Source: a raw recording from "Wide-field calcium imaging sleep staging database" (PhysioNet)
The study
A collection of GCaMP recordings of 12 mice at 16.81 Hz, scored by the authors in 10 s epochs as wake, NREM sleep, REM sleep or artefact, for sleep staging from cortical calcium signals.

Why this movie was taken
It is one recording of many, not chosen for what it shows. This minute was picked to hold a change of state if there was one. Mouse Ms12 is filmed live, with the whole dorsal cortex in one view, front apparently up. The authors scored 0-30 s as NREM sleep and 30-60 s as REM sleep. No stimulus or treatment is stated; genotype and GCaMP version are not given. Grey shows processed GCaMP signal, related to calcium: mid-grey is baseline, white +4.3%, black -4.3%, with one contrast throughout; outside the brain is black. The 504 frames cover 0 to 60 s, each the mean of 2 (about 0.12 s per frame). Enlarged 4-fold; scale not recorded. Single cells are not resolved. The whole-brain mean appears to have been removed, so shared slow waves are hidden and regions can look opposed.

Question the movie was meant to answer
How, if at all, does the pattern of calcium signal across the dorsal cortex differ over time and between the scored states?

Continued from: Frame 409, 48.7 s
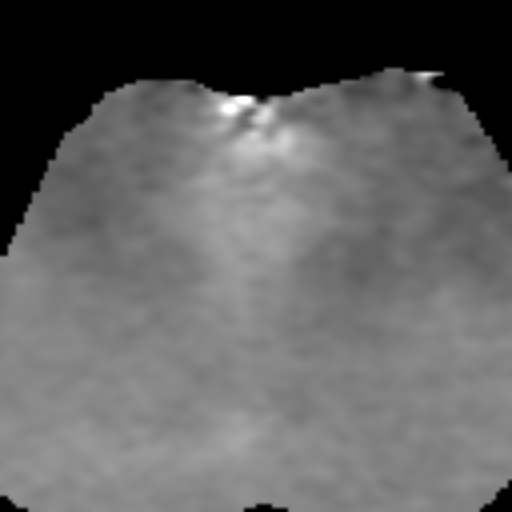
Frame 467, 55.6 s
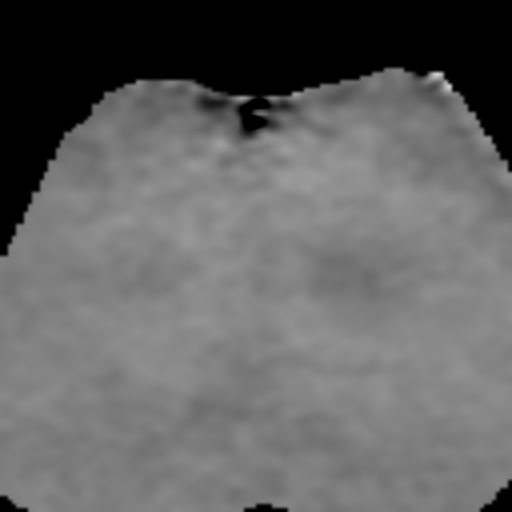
The sleeping cortex holds its medial-dominant REM pattern for several seconds, adds posterior activity, then lets the contrast fade. From 48.7 to 52.1 s anterolateral frontal cortex stays below the mean without a break, though less so for a moment at 51.4 s. Medial motor and probably cingulate-adjacent cortex stays raised at first on both sides, then weakens in one hemisphere, where somatosensory cortex is also lowest. Parietal cortex rises from about 50 s, and at 52.1 s stronger, unequal parietal and visual patches appear on the side with the weaker trough, followed by a second, smaller posterior rise at 53.7 s. Frontal cortex reversed from its usual NREM arrangement supports a sustained REM configuration, probably under cholinergic drive.

The contrast is slight at 54.4 s. By 55.6 s a shallow somatosensory dip remains, and the posterior midline, probably retrosplenial, is slightly below the mean. This decline over about 2 s outlasts typical GCaMP decay, so the networks probably converge gradually; slow blood-volume change could contribute. Similar lulls came and went earlier, as at 42.3 s, and shared activity is hidden, so this is not evidence that REM has ended.

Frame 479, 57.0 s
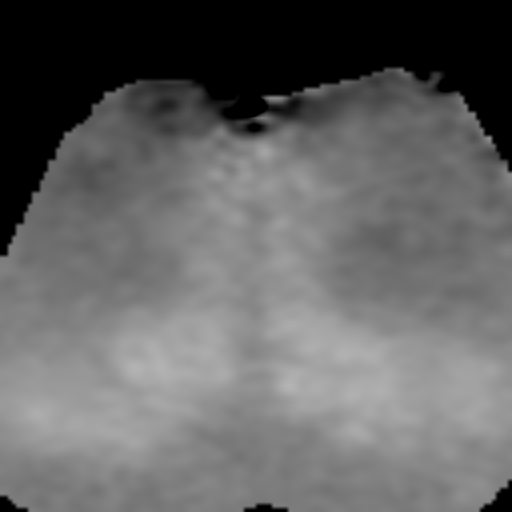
The parietal and visual networks leave the lull and rise together in about half a second, supporting the view that REM had not ended. Activity is nearly even until 56.1 s, apart from a brief bilateral frontal rise at 55.9–56.0 s, one of the few of this scored REM. Paired patches, probably parietal, then appear at 56.3 s and strengthen in place through 57.0 s, joined by lateral posterior, probably higher visual, cortex. Lateral frontal and somatosensory cortex falls, the somatosensory part more in one hemisphere. Medial motor cortex was already modestly raised and slips slightly, so it stands out only because its lateral neighbours drop.

This growth is fast enough for neuronal recruitment and suggests that linked parietal and visual networks are driven together, perhaps by a phasic REM input from the brainstem and thalamus; wave-like occipital activity of this kind is described in mouse REM (PMC9653484). The lateral fall may be partly relative to the posterior rise. The midline between the parietal patches is duller than the cortex flanking it, so this rise is not a sinus signal. The most posterior midline cortex stays near baseline, so retrosplenial participation is incomplete. A brief arousal remains possible.

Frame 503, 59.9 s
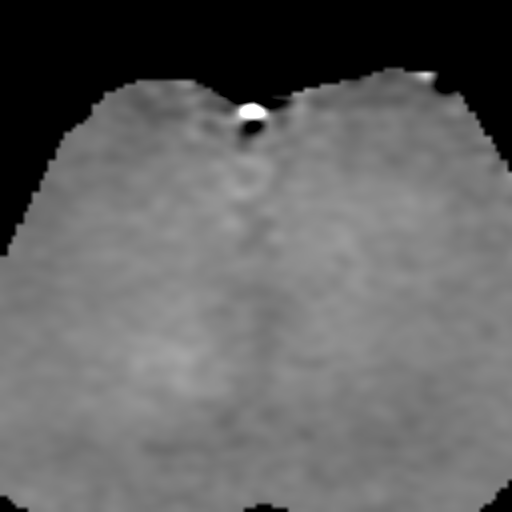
The parietal and visual networks hold their REM activation for over a second, become lopsided, then let go. Paired parietal activity persists from 57.0 to 58.4 s but weakens in one hemisphere. In the other it stays strong and is joined at 58.2–58.4 s by a brighter lateral, probably higher visual, patch, while somatosensory cortex stays lowest on the weaker side. A simple subtraction of the mean cannot create this asymmetry, so phasic thalamic or brainstem drive probably recruits the hemispheres unequally, though region-weighted mean removal or uneven illumination could contribute. Medial motor cortex is near the mean on the weaker side and modestly raised on the stronger one, so it does not follow the strong posterior rise closely.

The stronger side is still clearly raised at 58.9 s, fades by 59.4 s, and only a faint one-sided parietal patch remains at 59.9 s, by which time somatosensory cortex has risen above the mean on both sides. This takes over a second, longer than GCaMP decay alone is likely to need, so neurons probably fell quiet gradually. As in earlier lulls, this does not show that REM has ended. Over the minute, recurrent anterolateral frontal episodes gave way to longer-lasting medial and posterior patterns, but one gradual transition cannot establish a general REM signature.

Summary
Thalamocortical and callosal circuits link areas across the two hemispheres, and GCaMP reports their pooled calcium relative to the rest of the cortex. During scored NREM (0-30 s), anterolateral frontal and probably orofacial sensorimotor cortex pulsed repeatedly on both sides, at irregular intervals of about 0.6-2.6 s (for example at 9.9, 15.7, 20.5 and 26.2 s), usually beside low medial motor cortex. Posterior rises alternated with these pulses and lasted no more than about 0.6 s, probably reflecting regional up and down states. From 28 to 31 s the frontal excess shrank as medial motor cortex climbed to the mean. From 33 to 39 s a somatosensory trough persisted without a break, at first under a renewed frontal excess that collapsed at 37.5-37.9 s, as a strip from retrosplenial to medial motor cortex stood out. At 48.7-52.1 s medial motor cortex was high, later mainly in one hemisphere, and anterolateral frontal cortex low. Parietal and visual activity then stayed raised for seconds, peaking at 52.1 and 57-58.4 s, and faded by 59.9 s. Cholinergic drive in REM probably favours these medial and posterior networks, but it was not measured.

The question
The movie answers this partly. Regional calcium patterns differ between the halves of this minute in tempo and place. Posterior fluctuations faster than about 0.6 Hz fall to roughly a third of their NREM variance from the first scored REM epoch, frontal ones to a little over half, and posterior rises lengthen from under a second to several seconds. The spatial change is more gradual: frontal excess lasts to about 37.5 s, and near-even moments occur in both states (1.9 and 55.8 s), so no single frame identifies the state. The fall of lateral frontal cortex and the retrosplenial and visual rise agree with other mouse imaging of REM; the medial motor rise does not (PMC9653484). In another REM period of this mouse, lateral frontal cortex was again low and parietal cortex high at first, but somatosensory cortex was high and no long medial strip formed. Fast posterior fluctuations were small there too, but also in wake, so they do not mark REM alone. Removing the whole-brain mean hides shared slow waves, and one transition cannot separate sleep state from drift or the slow vessel dilation of REM (PMC7758068).

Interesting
1. Medial and anterolateral frontal cortex exchange dominance between 34 and 49 s, crossing near 38.5 s, after the scored boundary. These networks may respond differently to REM neuromodulation. I am fairly sure of the exchange, unsure of its cause or generality. Align many transitions to EEG and EMG, with acetylcholine imaging and haemodynamic correction.

2. Frontal episodes brighten in place, and posterior cortex dips at the same moment (12.4, 20.5 s), with posterior rises before as well as after them. Separate local up states may outnumber travelling waves. I am fairly sure of the opposition, but it also appears in wake recordings processed the same way, so mean removal may create much of it. Faster imaging without mean removal, plus paired frontal and parietal recordings, would test it.

3. Parietal and visual activity becomes one-sided at 57.0-58.4 s in scored REM. Phasic input may recruit the hemispheres unequally. Confidence is low: simple mean subtraction cannot create asymmetry, but pixel-wise regression or uneven illumination might. Compare raw signals with eye movements and twitches, then silence the callosum.

